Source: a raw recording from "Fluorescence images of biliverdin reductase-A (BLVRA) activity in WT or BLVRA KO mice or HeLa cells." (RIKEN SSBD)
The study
SV40 large T-immortalised mouse embryonic fibroblasts, wild-type or Blvra-/-, expressing NIR-GECO1-P2A-EGFP were imaged before and after 1 µM ionomycin (a Ca2+ ionophore) in two independent experiments. NIR-GECO1 needs biliverdin as its chromophore; biliverdin reductase-A converts biliverdin to bilirubin.

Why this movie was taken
It is one of several recordings made to compare the two genotypes; this one is Blvra-/-. Left, grey: NIR-GECO1 (635 nm excitation), an inverse indicator that dims when Ca2+ rises; weak signal may include autofluorescence. Right, green: free EGFP (488 nm) in the same field, an expression reference, not a calcium sensor. Single confocal plane, 20x, 1.242 µm/pixel; 30 unevenly spaced frames, 0 to 769 s. Ionomycin timing is not recorded; addition is inferred between frames 3 and 4 (41-61 s), where the raw field jumped 29 µm and focus may have shifted. The jump was removed by translation and cropping. Light smoothing, fixed contrast per channel, gamma 0.7, no bleach correction; the brightest EGFP pixels saturate. Brightness cannot be compared between panels or movies.

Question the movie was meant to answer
In Blvra-/- fibroblasts, does NIR-GECO1 signal change around and after ionomycin addition, relative to EGFP, and in which cells?

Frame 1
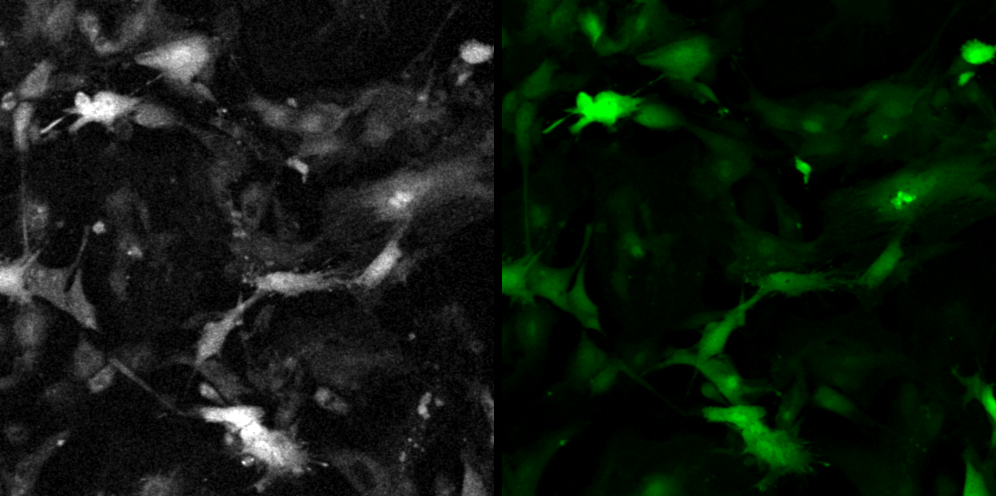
These Blvra-/- fibroblasts are at rest, before the inferred ionomycin addition, and many already carry clear NIR-GECO1 signal. The sensor fluoresces only after binding biliverdin, which heme oxygenase makes from heme. Biliverdin reductase-A normally converts this to bilirubin, so its loss should leave more chromophore for the sensor, though one genotype alone cannot show that. P2A separates the sensor and EGFP during translation of one message, so EGFP reports expression without sensing Ca2+.

Fibroblasts keep cytosolic Ca2+ near 100 nM by pumping it out of the cell and into the ER. Ionomycin carries Ca2+ across membranes and empties stores, often drawing in further entry, so functional NIR-GECO1 should dim while EGFP holds.

The chain of spindle-shaped cells and the spiky cluster below it are bright for both reporters, consistent with loaded sensor and low Ca2+, while flat, spread neighbours are faint in both, probably from weak expression. The match is imperfect: a cell between chain and cluster, and cells at the lower right edge, have EGFP but little NIR-GECO1 signal, perhaps from less biliverdin, higher Ca2+ or different protein turnover. Small bodies with near-infrared signal but little EGFP may be autofluorescent. A single frame cannot give resting Ca2+; the coming change in each cell is the test.

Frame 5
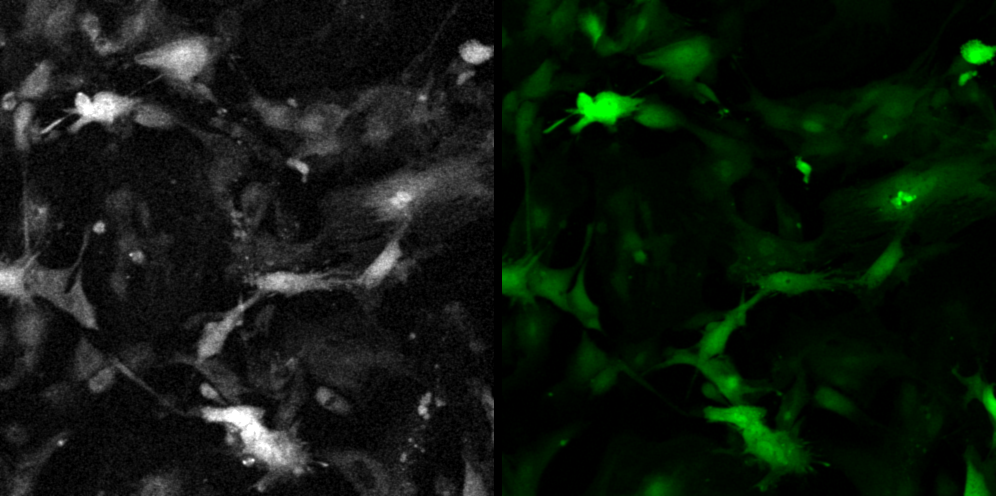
The fibroblasts have not yet shown a clear Ca2+ response. NIR-GECO1 signal holds in the spindle-cell chain, the spiky cluster and the branched cells opposite, with no dimming beyond frame-to-frame noise, and EGFP is equally steady. The cells also keep their shapes and thin processes, so there is no sign of contraction or blebbing.

The last two frames follow the field shift taken to mark ionomycin addition (these labels assume even spacing, so they run later than the true times). If the drug was added then, it may still be mixing or entering membranes, or extrusion by Ca2+ pumps may be keeping cytosolic Ca2+ low. NIR-GECO1 responds more slowly than many green indicators, but once Ca2+ has risen strongly it should dim within seconds. A real lag upstream of the sensor, or a later addition than inferred, is therefore more likely than sensor delay alone. The stable signal also argues against fast bleaching, making a later loss of NIR-GECO1 alone easier to interpret.

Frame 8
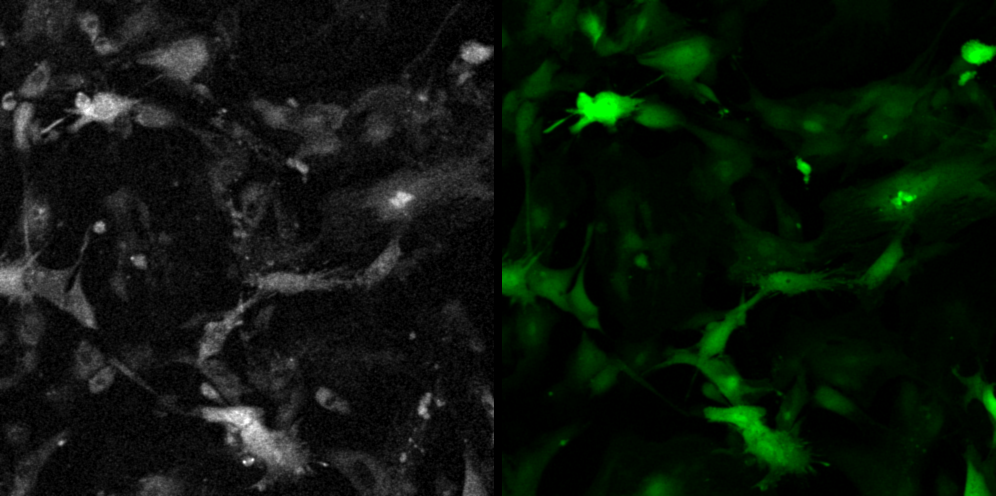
The fibroblasts are now responding: NIR-GECO1 dims while EGFP stays essentially unchanged, as expected if ionomycin is raising cytosolic Ca2+. The response sweeps across the field instead of starting everywhere at once. The large spindle cell at the top and the branched cells take most of their drop by the middle frame, and the left and middle chain cells fall over both last frames. The right end of the chain, the large spread cells above and below it and the spiky cluster fall mainly in the last frame. A spread across roughly half a millimetre in 20-40 s suggests drug reaching the cells by mixing from one side. Drop size also differs, from about a quarter in the branched cells to about two-thirds at the right end of the chain, perhaps from unequal Ca2+ extrusion or sensor load.

In each cell the fall probably combines ionophore build-up, store release and Ca2+ entry overtaking the pumps, and slow sensor kinetics. Steady EGFP argues against focus drift or sensor loss from leaking cells. Granular bodies and the inclusion in the spread cell above the chain keep their near-infrared signal, which argues against weaker excitation and fits Ca2+-insensitive autofluorescence. The compact oval cell below the chain also holds; it may be autofluorescent or may still keep its Ca2+ low. Bleaching is unlikely given the earlier plateau. The cells keep their outlines, so the Ca2+ rise has not yet caused visible contraction.

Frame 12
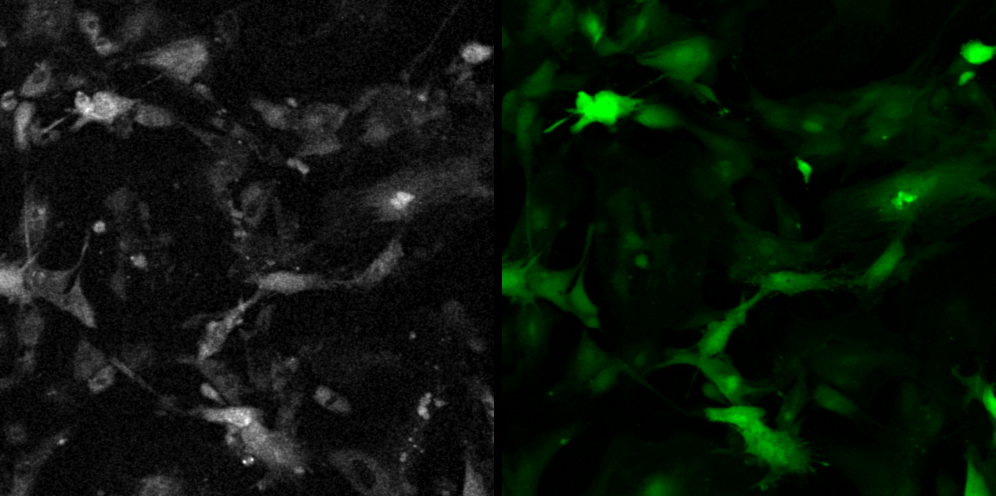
Most fibroblasts have passed from the earlier fall into a slow phase. The right end of the spindle-cell chain and the large spread cells above and below the chain settle at about a third to a half of their starting NIR-GECO1, consistent with Ca2+ staying raised. The spiky middle cell of the chain is an exception: its NIR-GECO1 brightens back by about a fifth while EGFP stays steady, then slips down again by the last frame. Store release, partial clearance and then sustained entry could produce such a rebound, but one cell is thin evidence. The cluster completes its first drop and its lower part keeps falling, to little more than a third, with EGFP nearly constant. The compact oval cell and the bright inclusion in the spread cell above the chain change little, and so does the star-shaped body of the branched group.

Probably stores are by now largely emptied, and continuing Ca2+ entry through ionomycin and store-operated channels is balanced by plasma-membrane pumps. The remaining signal need not mean low Ca2+, because Ca2+-bound NIR-GECO1 keeps some fluorescence and autofluorescence adds to it. Bleaching can explain little of the continuing fall in the cluster, since cells under the same light hold steady. The cells keep their attachments and processes, with no clear contraction or blebbing.

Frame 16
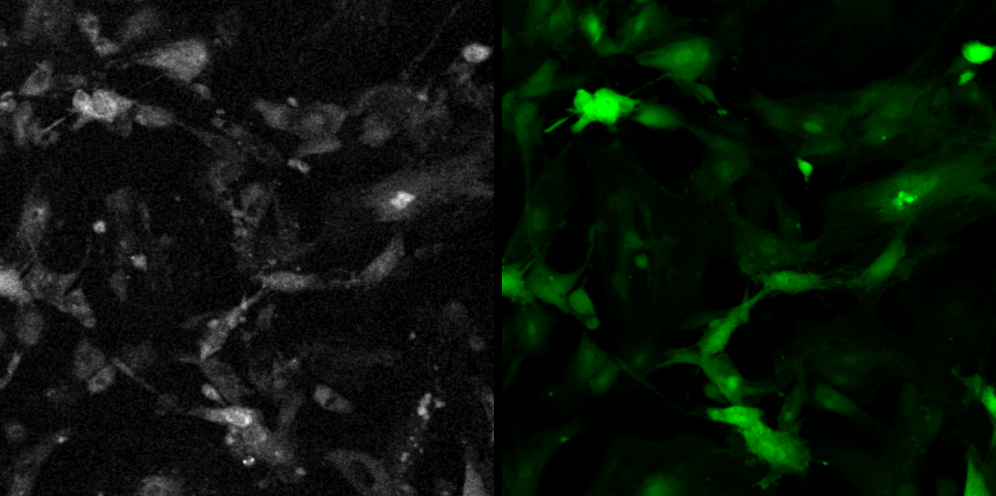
The fibroblasts keep NIR-GECO1 low, so Ca2+ probably stays raised, and they now begin to pull in. The large flat cell below the brightest EGFP cell draws back its upper edge as a smooth concave arc, opening a gap with the first small EGFP beads in it. In the branched cells the broad triangular arm narrows step by step to an oval lobe, its tip rounds into a small sphere, and EGFP in the lobe becomes about a quarter brighter as its cytoplasm thickens; their long processes thin and fade. The cluster's outer spikes also start to shorten. EGFP shows these changes while neighbouring cells stay as sharp as before, so they are retraction and not just dimming or a focus shift.

Sustained Ca2+ could drive this by activating myosin through calmodulin and myosin light-chain kinase, or by loosening adhesions through calpain. In detached breast tumour cells, ionomycin contracts the actin cortex along with myosin light-chain activity (PMC9913253), but nothing here reports myosin or calpain.

NIR-GECO1 still falls in some cells. The lower half of the cluster drops to about a fifth of its start while EGFP stays strong, and the spiky middle cell of the chain loses about another third, whereas the right end of the chain stays nearly flat. Compact bodies and the inclusion in the spread cell persist.

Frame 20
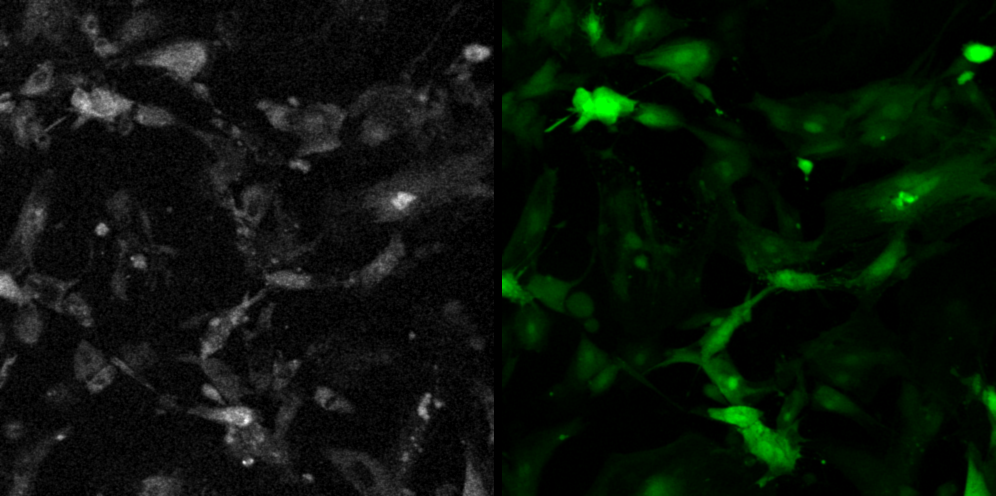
The fibroblasts now withdraw their thin margins quickly, while NIR-GECO1 stays low with no clear recovery, so Ca2+ probably remains raised. The curved edge of the large flat cell sweeps inward by about 40 µm in some 90 s and breaks into a row of EGFP-containing beads, which stay behind as the gap widens. The spindle cell beside it narrows and separates from its neighbours, the branched cells lose their long processes, and the spiky middle cell of the chain begins to shorten while its EGFP becomes denser.

Myosin pulling on weakened adhesions could drive this. The beads may be cytoplasm trapped in retraction fibres or pinched off as thin membrane collapses under tension; in other cells, retraction fibres swell and pearl in this way when membrane tension rises (PMC7617726).

One branched cell has begun to leak. Its oval lobe rounds into a smooth sphere, yet EGFP there falls by almost two-thirds, fastest in the last step, and the small sphere and the adjoining cell body fade with it. Cells around it keep their EGFP and sharpness, so loss through a permeabilised membrane is more likely than movement out of focus. A sphere that holds its outline as it empties suggests pores or a small tear and not yet a burst. EGFP is no longer a steady reference there.

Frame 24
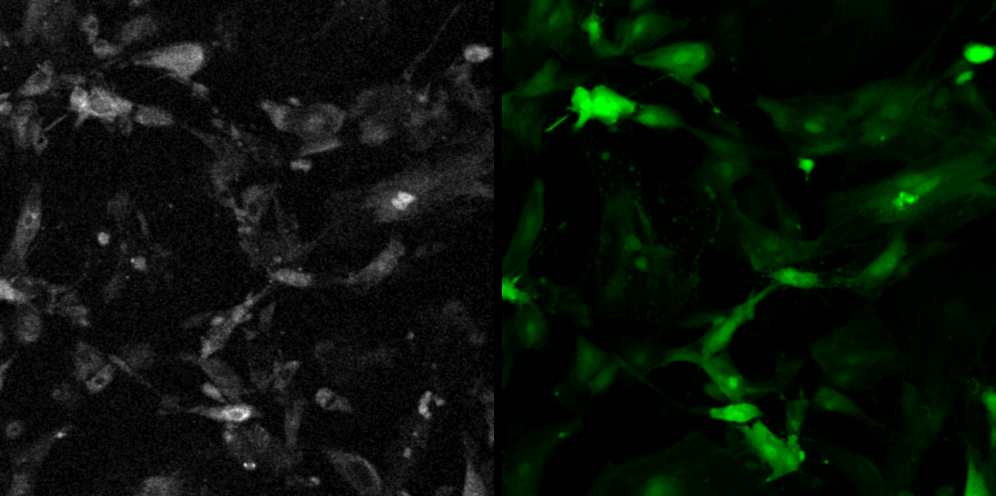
One branched cell has lost its membrane integrity. Its rounded lobe and the smaller sphere beside it, already depleted of EGFP, collapse in the first frame, and EGFP in the cell body drains over the next one or two, leaving faint ragged remains at about a tenth of the starting level. The star-shaped body touching it and most other neighbours keep their EGFP, so leakage through a ruptured membrane fits better than focus. A faint near-infrared mesh persists in the drained body, hardly changed while EGFP leaves, so that residue is probably autofluorescence or trapped material and not soluble sensor; it no longer reports Ca2+. A small branched cell at the lower right edge also loses more than half of its EGFP in these frames and shrinks to a ring, probably a second leak. Ca2+ overload could cause this by weakening the membrane's hold on the cortex, through calpain or mitochondrial failure, though these frames cannot show which.

Elsewhere retraction continues. The large flat cell's opposite margin now breaks into EGFP beads too, the chain's spiky cell keeps shortening, and a gap opens between the cluster's upper and lower cells. The upper cell compacts, so both its reporters brighten together, which is not Ca2+ recovery. The lower stays dim despite strong EGFP, so they differ in Ca2+, sensor loading or background signal. No cell shows clear NIR-GECO1 recovery.

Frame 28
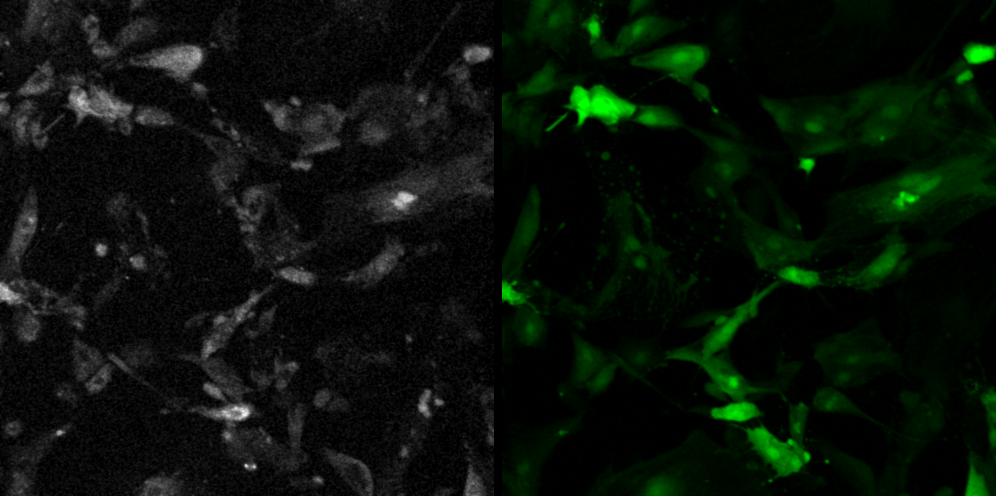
The fibroblasts stay in a sustained high-Ca2+ state, as far as the sensor shows: NIR-GECO1 does not recover in any cell, and most cells hold a plateau relative to EGFP. One late exception is the compact oval cell right of the cluster, teardrop-shaped in EGFP. It had kept most of its near-infrared signal, then loses about a third of it between two frames while its EGFP falls only about 5%. Both halves of its signal dim together and its broad end spreads and roughens in the same step, so a late Ca2+ rise with contraction is the likeliest reading, though a small move out of focus is possible. If so, much of its earlier signal came from working sensor in a cell that had kept its Ca2+ low, not from autofluorescence.

Retraction continues slowly. The large flat cell draws into a narrower body, leaving more EGFP beads and fine strands in its former footprint. The faint polygonal cell below the chain pulls its apex away from the spindle cell above, and a gap widens along that spindle cell's upper end. The lower cluster cell carries rounded, bleb-like knobs at its tip. Progressive, local withdrawal fits contraction against failing adhesions, but myosin and calpain remain guesses. No further cell shows an abrupt EGFP loss; one at the lower right edge fades slowly and develops dark voids, so it may be leaking or leaving the plane.

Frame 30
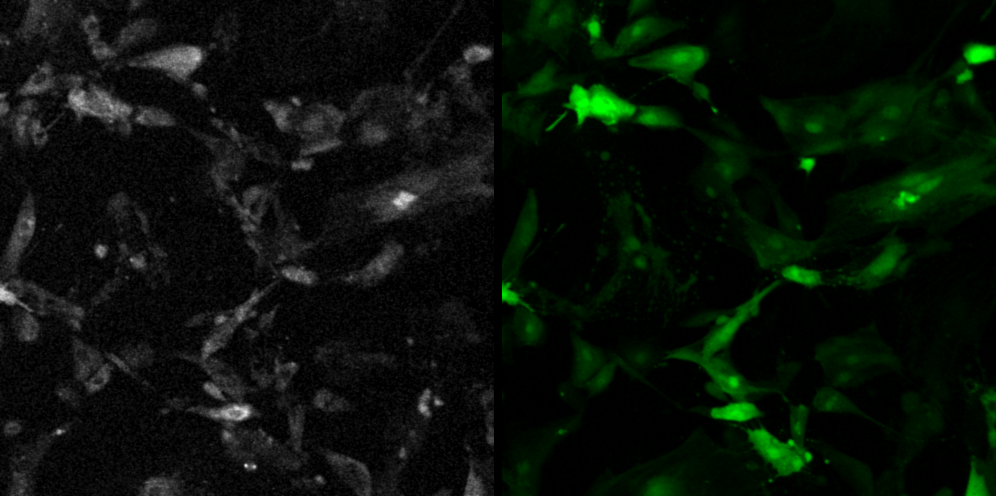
The fibroblasts have settled into a late plateau: over this last interval NIR-GECO1 neither recovers nor falls beyond frame-to-frame noise in the chain, the cluster or their neighbours, and EGFP stays nearly steady in most cells. Cytosolic Ca2+ is therefore probably still raised, with entry balancing extrusion. Retraction is slow, with only small changes at margins. EGFP beads in the large flat cell's former footprint stay about as bright as before, so these fragments are sealed enough to hold protein. No further cell ruptures abruptly, though the one at the lower right edge keeps losing EGFP.

Across the movie, these Blvra-/- cells answer the question with a yes. After a delay, NIR-GECO1 dimmed relative to EGFP in most cells that carried clear sensor signal: the spindle-cell chain, the large upper spindle cell, the spread cells above and below the chain, and both cluster cells, most deeply the lower one. Granular bodies and the inclusion barely changed, so their signal is probably insensitive to Ca2+, while the compact oval cell responded only late. Without a recorded addition time or untreated control, ionomycin remains the likely cause. Bleaching adds little, since several cells under the same light held nearly level after their drop.

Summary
Blvra-/- fibroblasts cannot use BLVRA to convert biliverdin to bilirubin, so more chromophore may remain for NIR-GECO1. The sensor dims when Ca2+ rises; EGFP shows whether the cell keeps its protein and shape. Times here are the recorded ones, up to about 45 s earlier than the evenly spaced labels.

At 0 s many cells carry clear NIR-GECO1 signal. It holds to about 103 s, then falls at 124-144 s while EGFP stays steady. The drop sweeps from the large upper spindle cell and the branched cells to the spiky cluster and the right end of the chain, as if drug arrived from one side. This fits ionomycin emptying stores and admitting Ca2+ faster than pumps remove it. Dimming then slows; the chain's middle cell briefly rebounds, the lower cluster cell keeps falling to about a tenth of its start by 589 s, and no cell shows lasting recovery by 769 s.

From about 290 s cells change shape. The large flat cell retracts, leaving EGFP beads, and the chain's spiky cell shortens into a compact body. One branched cell rounds, leaks EGFP from about 413 s and is nearly empty by 530 s; a small cell at the lower right edge does the same at 501-589 s. Retraction slows by the end.

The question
Yes, partly answered. NIR-GECO1 falls relative to EGFP after the inferred addition in most cells with clear sensor signal. The 0 and 165 s frames give the cleanest evidence, because outlines and EGFP are nearly unchanged: the right end of the chain loses about two-thirds, and the other chain cells, the upper spindle cell, the spread cells above and below the chain and both cluster cells lose roughly 35-55%. Granular bodies and the inclusion change little, and the compact oval cell drops clearly only at 648 s.

Later frames are weaker evidence because cells retract and some leak; leaking cells must be excluded. Bleaching is minor, since several cells stay nearly level after their drop. There is no recorded addition time or untreated control, but four sister recordings, two of each genotype, also dim within one to four frames of the field jump, so ionomycin is the likely cause. Dimming in wild-type cells too shows that the response does not require BLVRA loss; how that loss changes brightness or response size cannot be judged from these separately scaled movies.

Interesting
1. The large flat cell leaves rows of EGFP beads as it retracts (about 290-769 s), its edge moving about 40 µm in 90 s at its fastest. They may be cytoplasm trapped in retraction fibres or pinched-off fragments, and they hold their EGFP. Retraction is fairly certain; the mechanism is not. Test with a membrane dye, Ca2+-free medium plus BAPTA-AM, blebbistatin and calpain inhibitors.

2. Two touching cluster cells diverge: by 589 s the upper keeps NIR-GECO1 signal while the lower is dim, though both hold EGFP. They could differ in Ca2+, biliverdin loading or autofluorescence; the upper cell's compaction brightens both reporters, so thickness alone does not explain it. The difference is clear, its cause uncertain. Test with added biliverdin, a red Ca2+ sensor, z-stacks and sensor-free cells.

3. One branched cell rounds and loses EGFP over about two minutes, ending in collapse, while most neighbours survive similar exposure. A near-infrared residue stays behind, so part of the late signal in other cells may not be soluble sensor either. Leakage is probable, but its link to Ca2+ is a guess. Test with propidium iodide, a mitochondrial potential dye, and vehicle and Ca2+-free controls.

